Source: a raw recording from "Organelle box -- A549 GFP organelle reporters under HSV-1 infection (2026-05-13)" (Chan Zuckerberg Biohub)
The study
Live A549 human lung adenocarcinoma cells, each well carrying one of eight GFP-tagged organelle markers, are filmed either uninfected or infected with mCherry-tagged herpes simplex virus 1 at MOI 3, so that organelles can be followed with and without virus.

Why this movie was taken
It is one of 8 uninfected control fields (well A5) for the RPL36 marker, to be compared with 15 infected fields (well B5). Top left: GFP-RPL36 (ribosomes), a maximum projection that may not span the cells' whole depth. Top right: label-free phase reconstructed from brightfield, one plane. Bottom left: the virus's mCherry channel, one plane; no virus was given here. Bottom right: Hoechst (DNA), one plane. Spinning-disk confocal, 0.352 µm per pixel. There are 8 frames, every 3 h from 0 to 21 h, timed from virus addition to the infected wells. Cells can move, divide or detach unseen between frames. Fluorescence is shown at reduced size, gamma 0.7 and fixed contrast; the brightest parts can saturate. Bleaching, drift and focus are uncorrected. Fields of one well may overlap and are not independent replicates. Nobody chose this field for what it shows.

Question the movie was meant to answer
Without virus, what do the ribosome marker, cell shape, cell number and nuclei do over 21 h, as a baseline for the infected wells?

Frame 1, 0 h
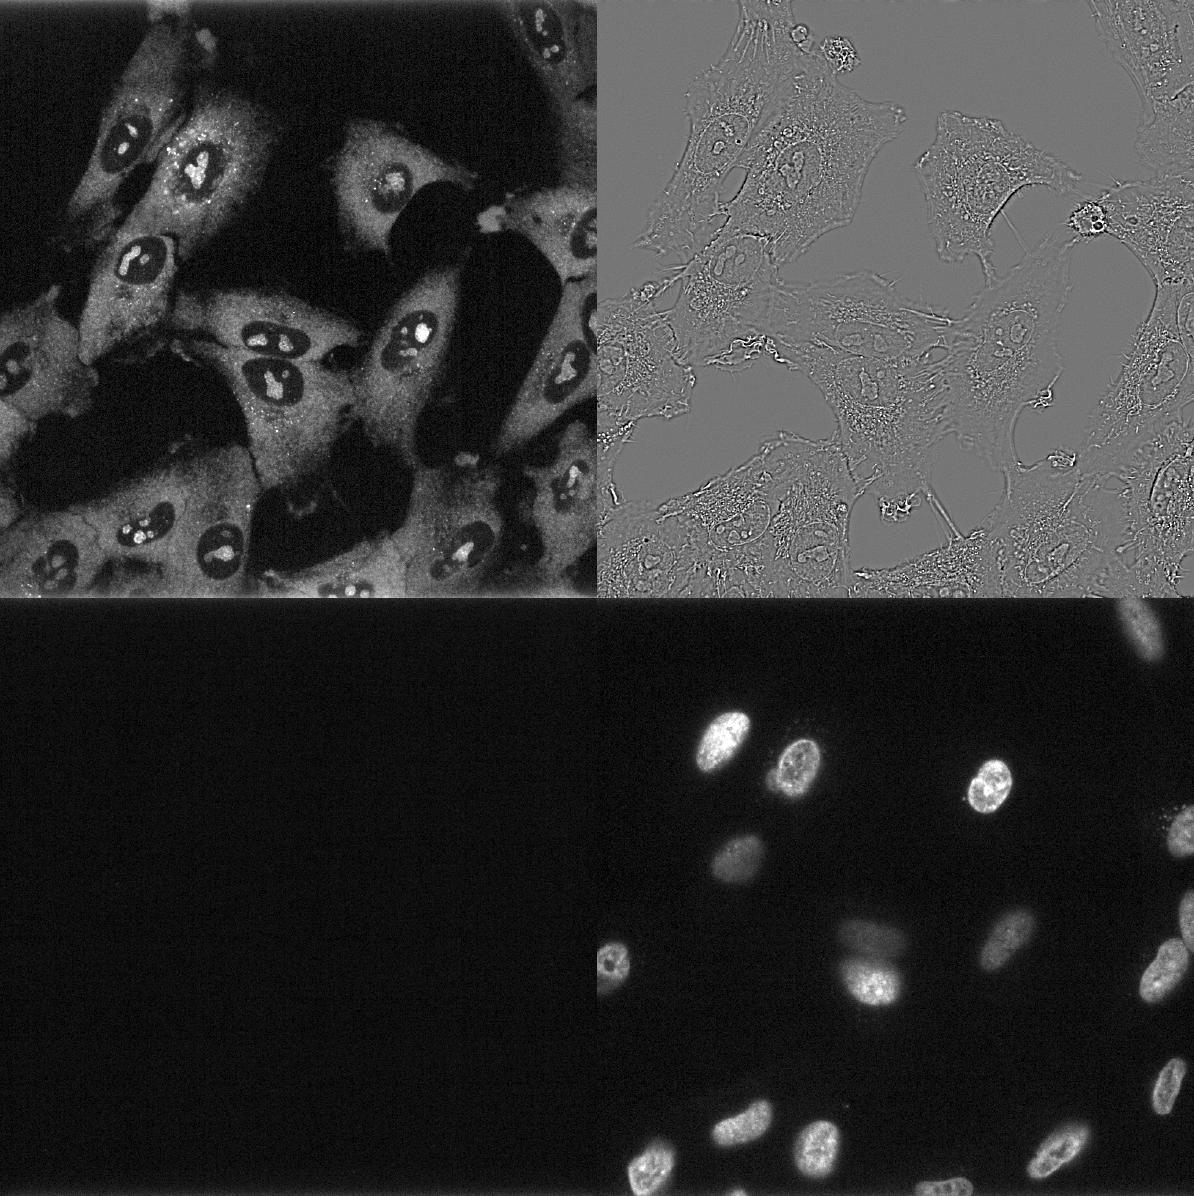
These A549 cells are running the ribosome assembly line that the infected wells will be compared against. RPL36 is a protein of the large (60S) ribosomal subunit. From other work, such proteins are made in the cytoplasm, imported into the nucleolus, built onto rRNA there, and exported within the maturing subunit, while unassembled copies are degraded in the nucleoplasm (shown for RPL27-GFP and others in HeLa, PMC1885954). GFP-RPL36 matches that route: it fills the cytoplasm and concentrates in one to several irregular nucleoli per nucleus, while the nucleoplasm between stays dark, as expected if export and degradation leave little of the protein there. The label cannot separate assembled ribosomes from free protein. HSV-1 is known to remodel the nucleus and nucleoli and to take over translation, so this distribution is what infection might disturb.

At 0 h the cells are in interphase, adherent and well spread, with ruffled edges and thin processes, and they leave open ground into which they can migrate or divide. About 19 nuclei are at least partly in view, mostly smooth ovals with no condensed mitotic chromosomes. One carries a small DNA-containing bud, probably a bleb or micronucleus, and another is cleft; such irregularities are common in cancer lines. Hoechst brightness differs between neighbours, but single-plane focus and dye uptake could explain this as well as DNA content. The mCherry channel is empty, as expected without virus.

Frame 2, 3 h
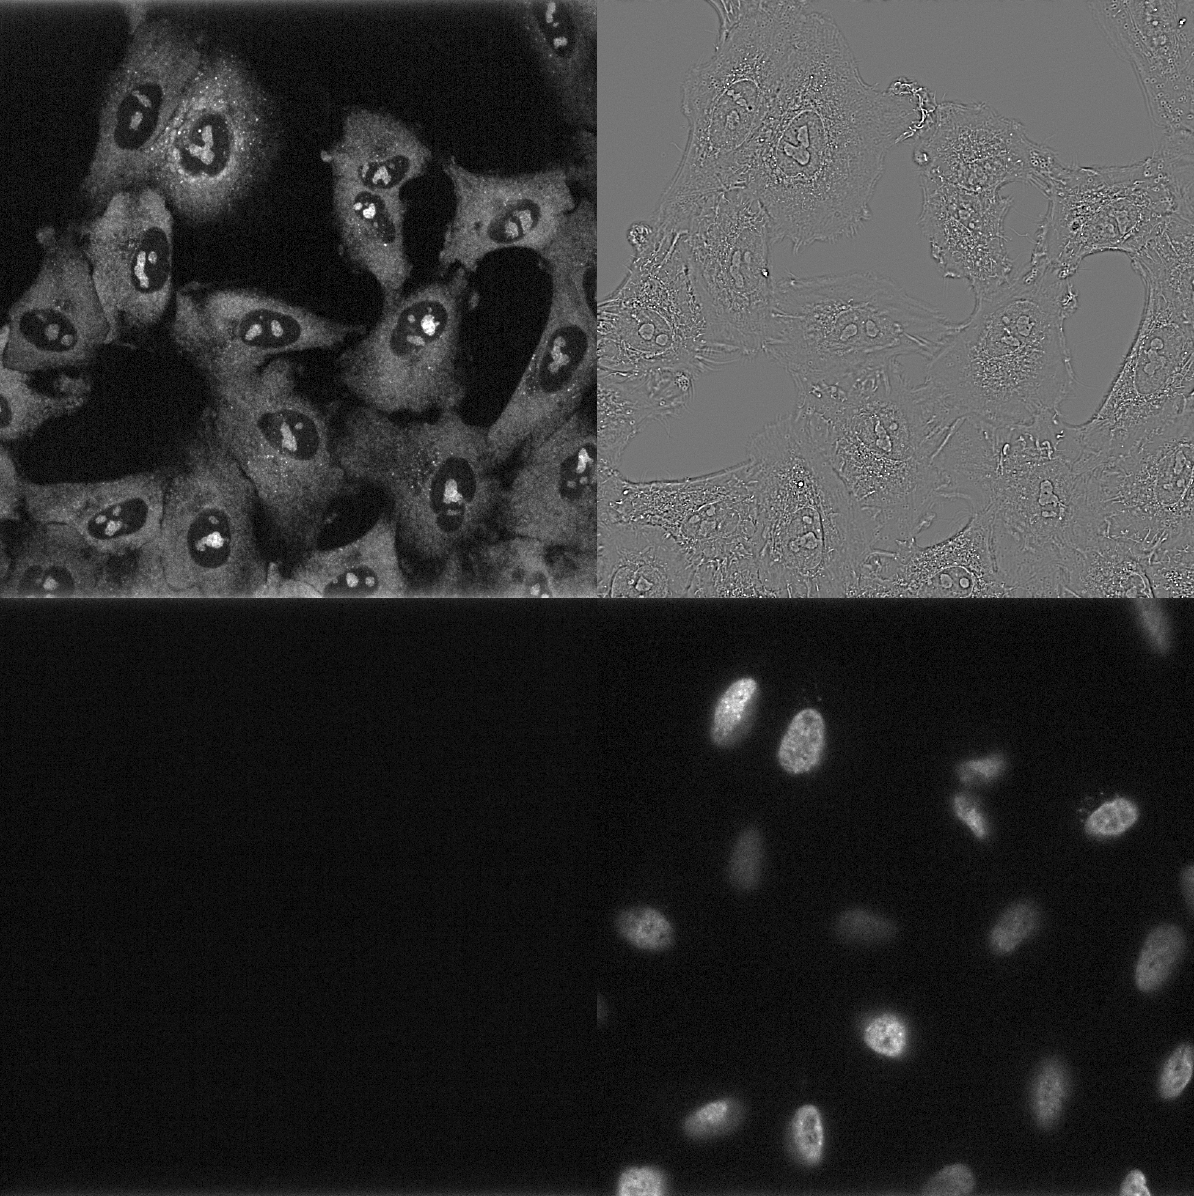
One cell has probably divided. The cell near the top centre that had a single bright, cleft nucleus at 0 h is replaced by a pair of smaller nuclei, about 200 µm² each against 250 µm², lying close together with the cytoplasm pinched between them. Migration could bring two cells together, but their size and position favour sisters. They are also much dimmer in Hoechst, but nearly every nucleus in the field is dimmer and blurrier here, so a focus change explains part of that and DNA content cannot be read from it. Both presumed daughters already concentrate GFP-RPL36 in nucleoli. In other mammalian cells nucleoli disassemble in mitosis and re-form at its end, so ribosome production has probably restarted.

Elsewhere cells migrate: the two whose nuclei nearly touched have moved apart, and one from the edge with DNA-positive specks beside its nucleus has crawled inward. About 21 nuclei are at least partly in view; entry at the edges accounts for some of the rise. The nuclear bud is no longer visible, but it may be out of plane. GFP-RPL36 distribution is otherwise unchanged and mCherry stays empty.

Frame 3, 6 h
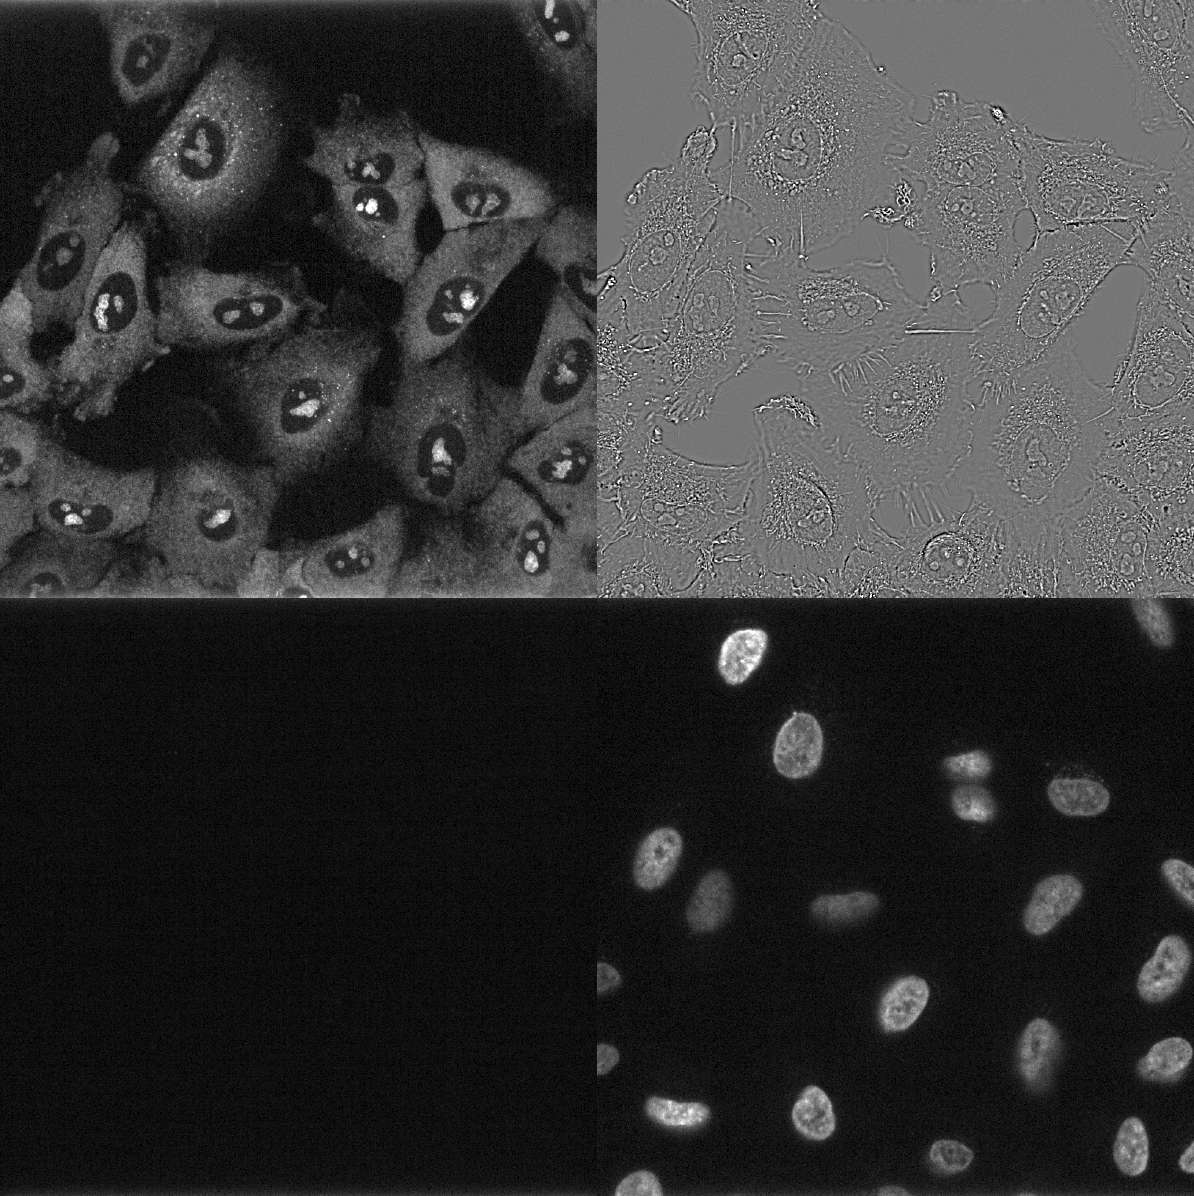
The cells spent these three hours migrating and rearranging, with no clear new division. The two large cells that had been side by side near the upper edge separated. On the left, two neighbours slid past each other, and the cell below the sister pair stretched toward the cell to its right, narrowing the open ground between them. Straight, thin processes behind or beside some cells are probably retraction fibres, left where adhesions released late.

The presumed sisters remain together, with a boundary now clearer between them, supporting division. Their nuclei look rounder and fuller, as expected in early G1, though sharper focus across the Hoechst channel may contribute. About 24 nuclei are at least partly in view, and the rise is explained by edge entry.

The specks stay with their nucleus as its cell moves. They are probably Hoechst-stained mitochondrial DNA or dye in lysosomes. Nucleoli still hold concentrated GFP-RPL36, so migration occurs without disrupting that distribution; mCherry stays empty.

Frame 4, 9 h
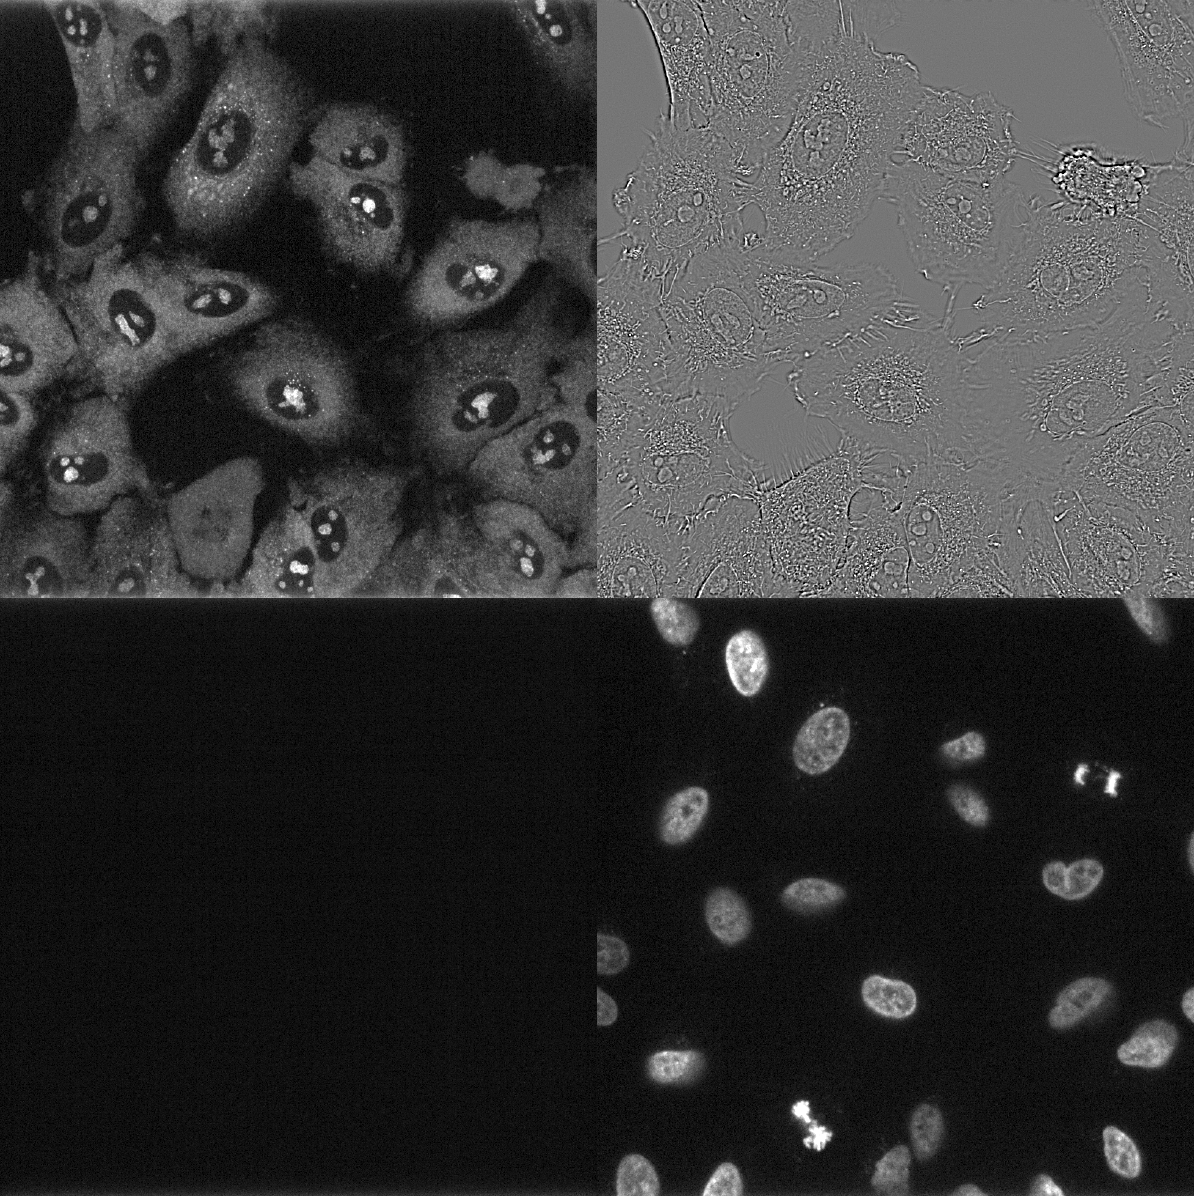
Two cells have entered mitosis, showing that this uninfected population is still cycling. At upper right, a cell is in anaphase: it has rounded up on thin retraction fibres, and two compact chromosome plates face each other. Its position and the surrounding Hoechst specks suggest it is the cell whose nucleus had specks beside it; those between the plates could instead be lagging DNA.

Near the bottom, another cell holds condensed chromatin in two ragged, unequal clumps nearly joined by chromosome arms, while staying fairly spread. A tilted early anaphase or a disordered prometaphase is likely; apoptosis seems less so, because it shows no blebbing or marked shrinkage.

Both cells have lost nucleolar GFP-RPL36, which is now diffuse, as expected when Pol I transcription stops and the nuclear envelope breaks down (in mouse fibroblasts rRNA synthesis stops and nucleoli disassemble as mitosis begins, PMC3347620). Infected wells must therefore be scored knowing that mitosis alone disperses this signal.

Interphase neighbours keep their nucleoli. One nucleus now has a deep cleft that splits it into two lobes in DNA, in phase and in the outline of the GFP-dark nucleus alike, so the infold is real and not a matter of focus. The presumed sisters' nuclei have moved apart, with their cells still touching. mCherry stays empty.

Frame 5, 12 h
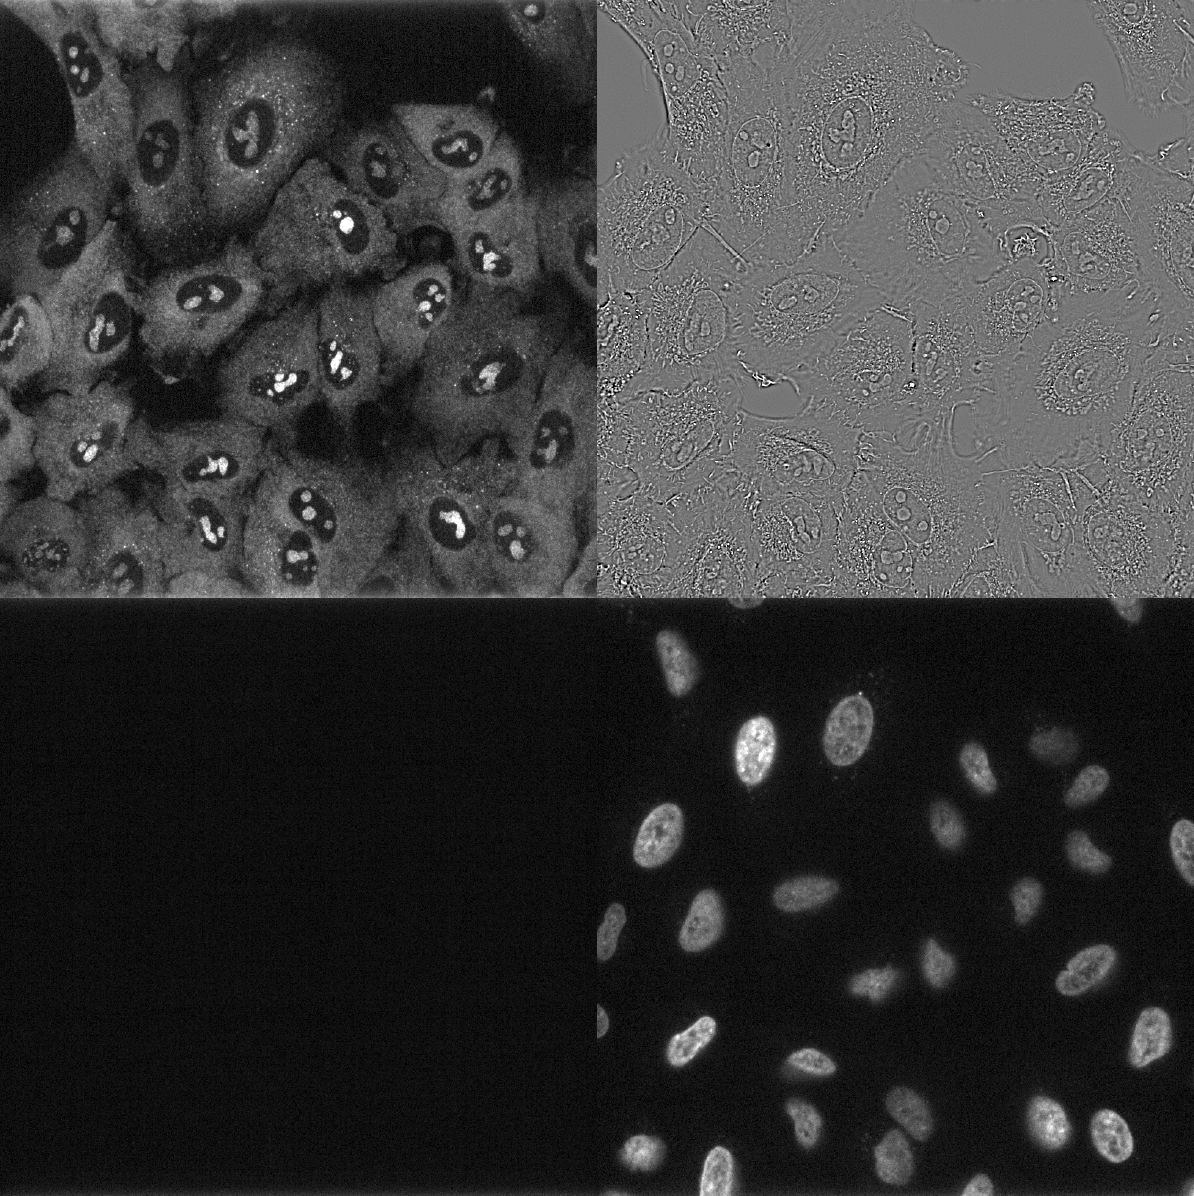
Both mitoses have finished, and two more cells have probably divided between frames. The anaphase cell has become two spread neighbours. Hoechst specks now lie beside one daughter's nucleus, favouring cytoplasmic specks over lagging DNA. The ragged chromatin near the bottom has been replaced by two separate nuclei of similar size, so that cell was dividing and not dying. In the centre, a bright nucleus has given way to two smaller, dimmer ones with a cell boundary between them. The deeply cleft nucleus is probably replaced by another such pair, whose bright nucleoli resemble its own, though that assignment is less certain. About 32 nuclei are now at least partly in view.

The presumed daughters hold GFP-RPL36 in nucleoli again, so mitotic dispersal is reversed within three hours, probably as Pol I restarts. At lower left, a rounder cell has many small nucleolar fragments in an otherwise dark nucleus. It is probably another newborn: its nucleus is small, about 180 µm², a second nucleus has appeared just beyond it at the field edge, and scattered fragments fit nucleoli still re-forming in early G1. Prophase, which its mottled chromatin could also suggest, is less likely. Spreading daughters and migrating cells have closed much of the open ground; mCherry stays empty.

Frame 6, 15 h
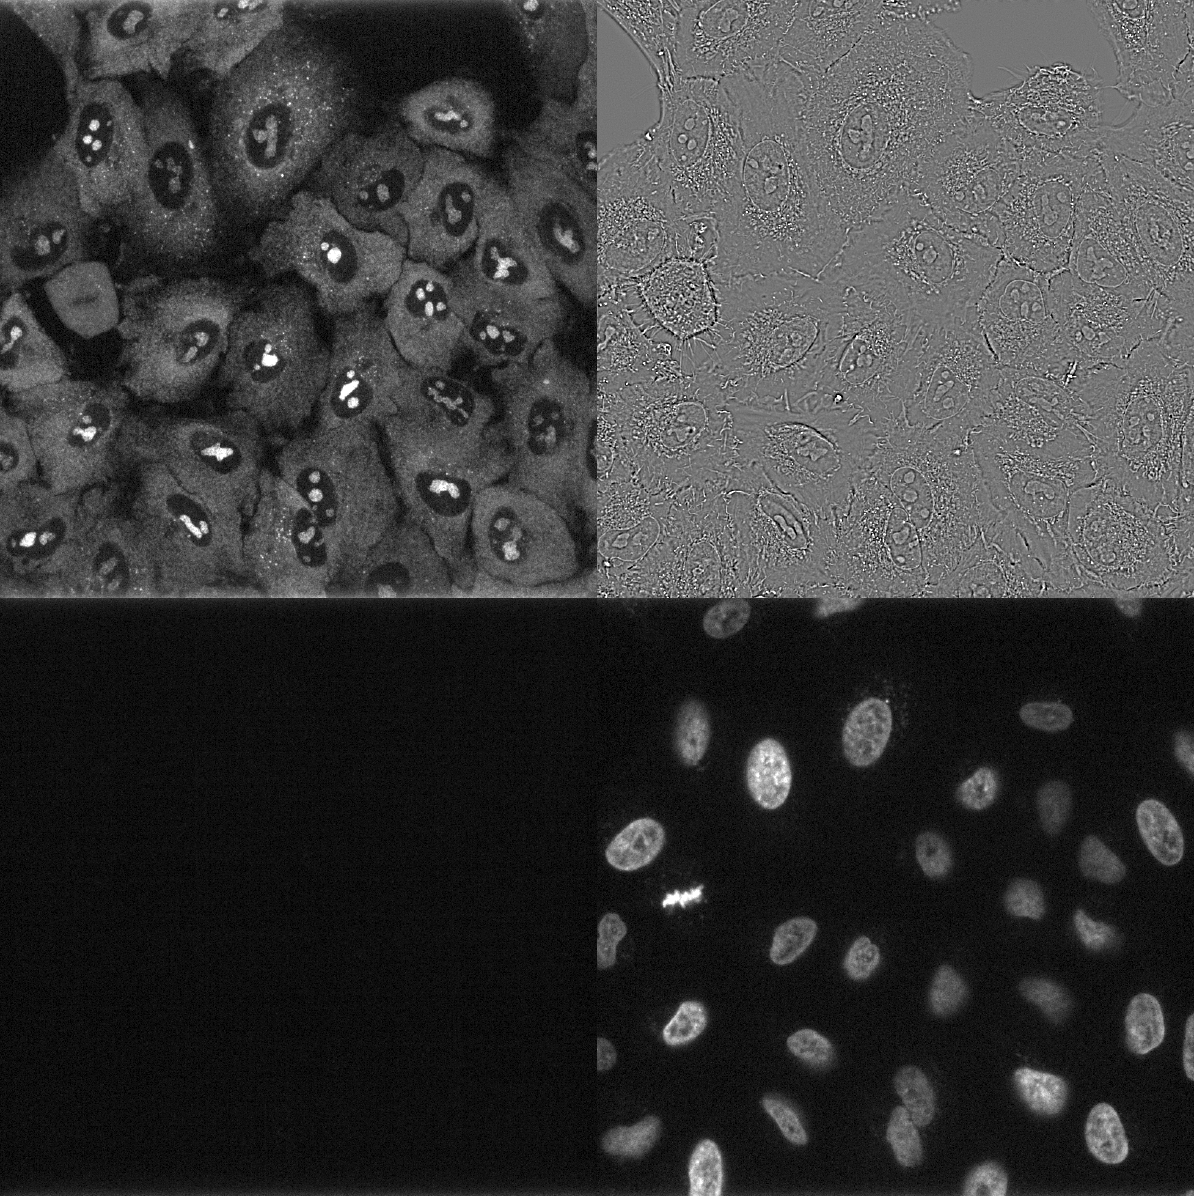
The population keeps cycling: one cell is now in metaphase and another has probably divided. On the left, the cell that was elongated with clear nucleoli at 12 h has most likely rounded up, held by short retraction fibres. Its chromosomes form a single compact plate, and GFP-RPL36 is diffuse with no nucleoli, so nucleolar loss took less than three hours. This is a cleaner example of the mitotic dispersal seen at 9 h.

At right, the large notched nucleus has given way to two smaller, dimmer ones in neighbouring cells, probably sisters. Both already have several nucleoli, consistent with early G1.

The presumed newborn cell at lower left is advancing through G1: its nucleus has grown from about 180 to 230 µm², and its many nucleolar fragments have given way to a few large, bright nucleoli, probably by fusing.

About 35 nuclei or chromosome sets are in view, partly through edge entry. Interphase GFP-RPL36 distribution is unchanged and mCherry stays empty.

